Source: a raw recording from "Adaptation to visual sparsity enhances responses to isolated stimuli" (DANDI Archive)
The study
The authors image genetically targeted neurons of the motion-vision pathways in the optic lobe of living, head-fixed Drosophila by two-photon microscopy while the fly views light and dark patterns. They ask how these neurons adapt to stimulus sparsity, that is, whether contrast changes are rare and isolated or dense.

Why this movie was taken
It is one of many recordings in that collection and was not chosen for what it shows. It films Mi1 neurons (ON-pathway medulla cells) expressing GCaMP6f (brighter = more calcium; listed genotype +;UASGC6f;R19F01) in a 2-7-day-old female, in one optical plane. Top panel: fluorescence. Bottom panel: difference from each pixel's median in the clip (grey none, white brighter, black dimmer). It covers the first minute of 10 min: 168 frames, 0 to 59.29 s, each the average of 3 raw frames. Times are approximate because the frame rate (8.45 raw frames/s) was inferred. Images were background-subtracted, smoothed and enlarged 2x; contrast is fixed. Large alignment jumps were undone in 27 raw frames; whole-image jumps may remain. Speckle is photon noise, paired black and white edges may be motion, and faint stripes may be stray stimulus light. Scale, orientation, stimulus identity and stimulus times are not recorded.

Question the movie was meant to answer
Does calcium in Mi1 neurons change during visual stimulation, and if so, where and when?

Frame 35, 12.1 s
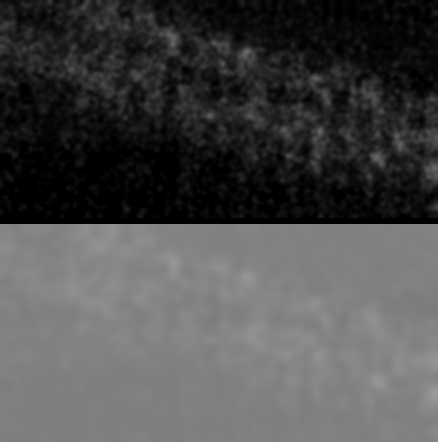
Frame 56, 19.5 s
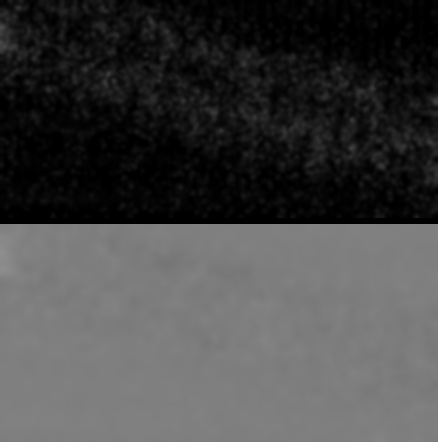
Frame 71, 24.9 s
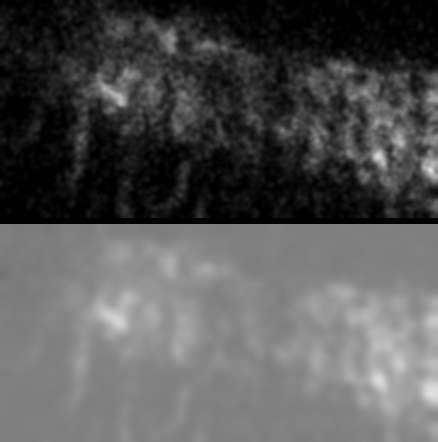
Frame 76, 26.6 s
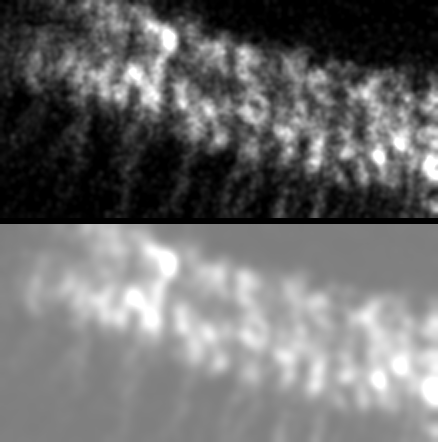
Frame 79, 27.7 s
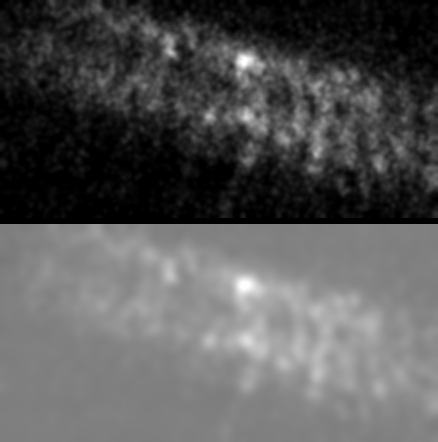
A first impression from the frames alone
Activity edges recur at several fixed columns, so the band behaves as segments a few columns wide. The notes stress one boundary column. The frames suggest at least two more recurring edges. One, farther out, bounds the residual activity at 8.2 s, is a bright arbor at 22.0, 26.6 and 44.0 s, and closes the far group at 55.7 s. Another, nearer the near end, leads at 44.0 s, bounds the residue at 45.4 s, keeps some at 47.2 s, and bounds the first response at 52.9 s. By eye the three edges are roughly evenly spaced, and each segment holds about three of the visible stripes. The stretch between the two inner edges often differs from its neighbours: it is dim beside active columns at 27.7, 37.3, 55.7 and 56.4 s. Since the medulla maps visual space, the simplest inference is a stimulus on a coarse grid or with fixed-width bars, imprinted on Mi1 columns. Shared input to groups of columns is a less likely but more novel option. Even spacing is an eye estimate.

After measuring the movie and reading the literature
Evenly spaced brain "segments" do not hold up
Sharp activity borders in this fly's visual neurons are real in the frames that were picked, but in the other frames they do not return to the same three places, and at least some of them are snapshots of a response wave passing along the brain's map of visual space.

What speaks against the finding comes first. In 21 event profiles from frames the reader did not name, edges at the three claimed places are no stronger than after random shifts (p=0.71, 0.32, 0.58; joint 0.55). In the 11 named frames they are (joint p=0.001), but those were picked for their edges. None of the 5 other movies shows three segments. Tests with the stimulus record or the full 10 minutes could not be run.

Mi1 cells repeat once per medulla column, and neighbouring columns look at neighbouring points in space. A patterned stimulus therefore leaves a patterned stripe of activity, and any step must fall between columns. The question was whether this fly has a few privileged borders at equal distances.

The steps themselves are real: named frames cross half height near 84, 111-115 and 158-163 px of a 219 px band, and correlations over the minute are blocky. Edge density is also uneven. But the correlation borders lie 17, 21 and 60 px apart, the middle border wanders from 107 to 128 px, and the best-fitting period flips between 24 and 36-37 px when one block is dropped. The bright arbors at the edges are among the brightest resting tissue.

The other flies suggest an ordinary source. The time course of the main movie matches three of five (r=0.70, 0.58, 0.51). In those three, fronts sweep along the band in both directions; 10 of 12 fits, in windows chosen by eye, have |r| of at least 0.97. In the main movie 4 of 6 fits follow a sweep, one of them covering the borders at 55.7-56.4 s, where the front moves from 218 to 162 to 118 px. A displayed frame averages 0.355 s, so a smooth sweep can look like blocks. Yet only 4 of the 11 named frames lie in fitted sweeps; the steps at 8.2 s, 45.4 s and in the slow residue near 21-22 s are static. Stimulus imprinting is therefore likely (about 0.8), moving fronts as the main source only about even.

In the same three flies decorrelation recurs at 24-28 px along the band, on dim gaps in labelled tissue, as column borders would; in the main movie this relation is absent (r=+0.14). I first took 85-112 px for a general break in timing. Counted, it is extreme in 2 of 13 events, one of them small, so it may concern frames 156-160 alone.

Seen: steps, sweeps, shared time course. Untested: the stimulus, column identity and any shared input. The nearest opened paper, PMC13211874, maps Mi1 receptive fields with bars; the source paper could not be opened. Nothing new is established.

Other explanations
1. Static coarse grid or fixed-width bars (first reader's choice), about 0.2 as main cause: for, static steps in several named frames and uneven edge density; against, no stable even spacing, held-out frames negative, sweeps in the same protocol. 
2. Break or fold in the sampled retinotopic map at x about 85-112, about 0.25 (lowered): for, frames 156-160 latency step 1.72 frames, rank 0.99 among positions, and outward spread at 104-107; against, only 2 of 13 events have an extreme step there (156-160, and one flash of only -0.45 frame), the other 11 rank 0.22-0.84, and frames 150-153 cross it almost continuously.
3. Shared presynaptic input to groups of about three columns, about 0.02: for, correlation blocks; against, held-out test, wandering borders, no matching pattern in 5 other movies.
4. Motion, focus or fill artefact, about 0.05: residual shifts up to 3 px are smaller than the steps; but frames 117-121 have a filled right strip and 104-107 look blurred, so edges there are less certain.
5. Brightness of labelled tissue, contributory about 0.5: claimed columns are among the brightest at rest; dF/F does not remove all edges.
6. Three-frame averaging: each frame covers 0.355 s, in which a front moves 50-95 px in the other flies, so it can turn a smooth sweep into apparent blocks; plausible, not isolated (my simulation was uninformative).
7. Selection of edge-rich frames by eye, about 0.6 as a contributor to the apparent recurrence: named joint p=0.001 against held-out 0.55.

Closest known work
Nearest opened: PMC13211874 (passages), GCaMP6f Mi1 responses to full-field flashes and receptive fields mapped with 5-degree noise bars. Same: Mi1 ON responses and local receptive fields. Differs: averages over cells, no map of borders along the band. What is left as new: nothing established; only an unexplained timing step in one event of one fly.
PMC8371135 (opened, passages): receptive fields of medulla cells from bars, mainly Tm9; other cell type, no segment analysis.
PMC7515906 (opened, passages): two-photon medulla imaging with spatial and spectral stimuli; passages seen concern set-up and layers.
PMC5435463 and PMC6079023 (not opened, abstracts only): Mi1 connectivity to T4, and Mi1 calcium under L1 optogenetics; no multi-column segments mentioned.
Retinotopy of medulla columns is established knowledge, not read in a paper opened here.

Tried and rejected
Equal 37 px grid at 84/122/158: rejected. Fixed 24 px grid in main: unstable (p=0.06). A genuine break at 85-112 px in general: narrowed, only 2 of 13 events. Borders explained by dim gaps in main: not supported (r=+0.14), though supported in three other flies. Straight sweep in main frames 74-79: no fit. Flashes-only periodicity (38 px, z=5): seven near-identical flashes, counts as tissue pattern. Axon counts too noisy to give columns per segment, so 'three stripes' is unverified. Front simulation uninformative. Not runnable: 10 min of raw frames, stimulus comparison, half-element shift.

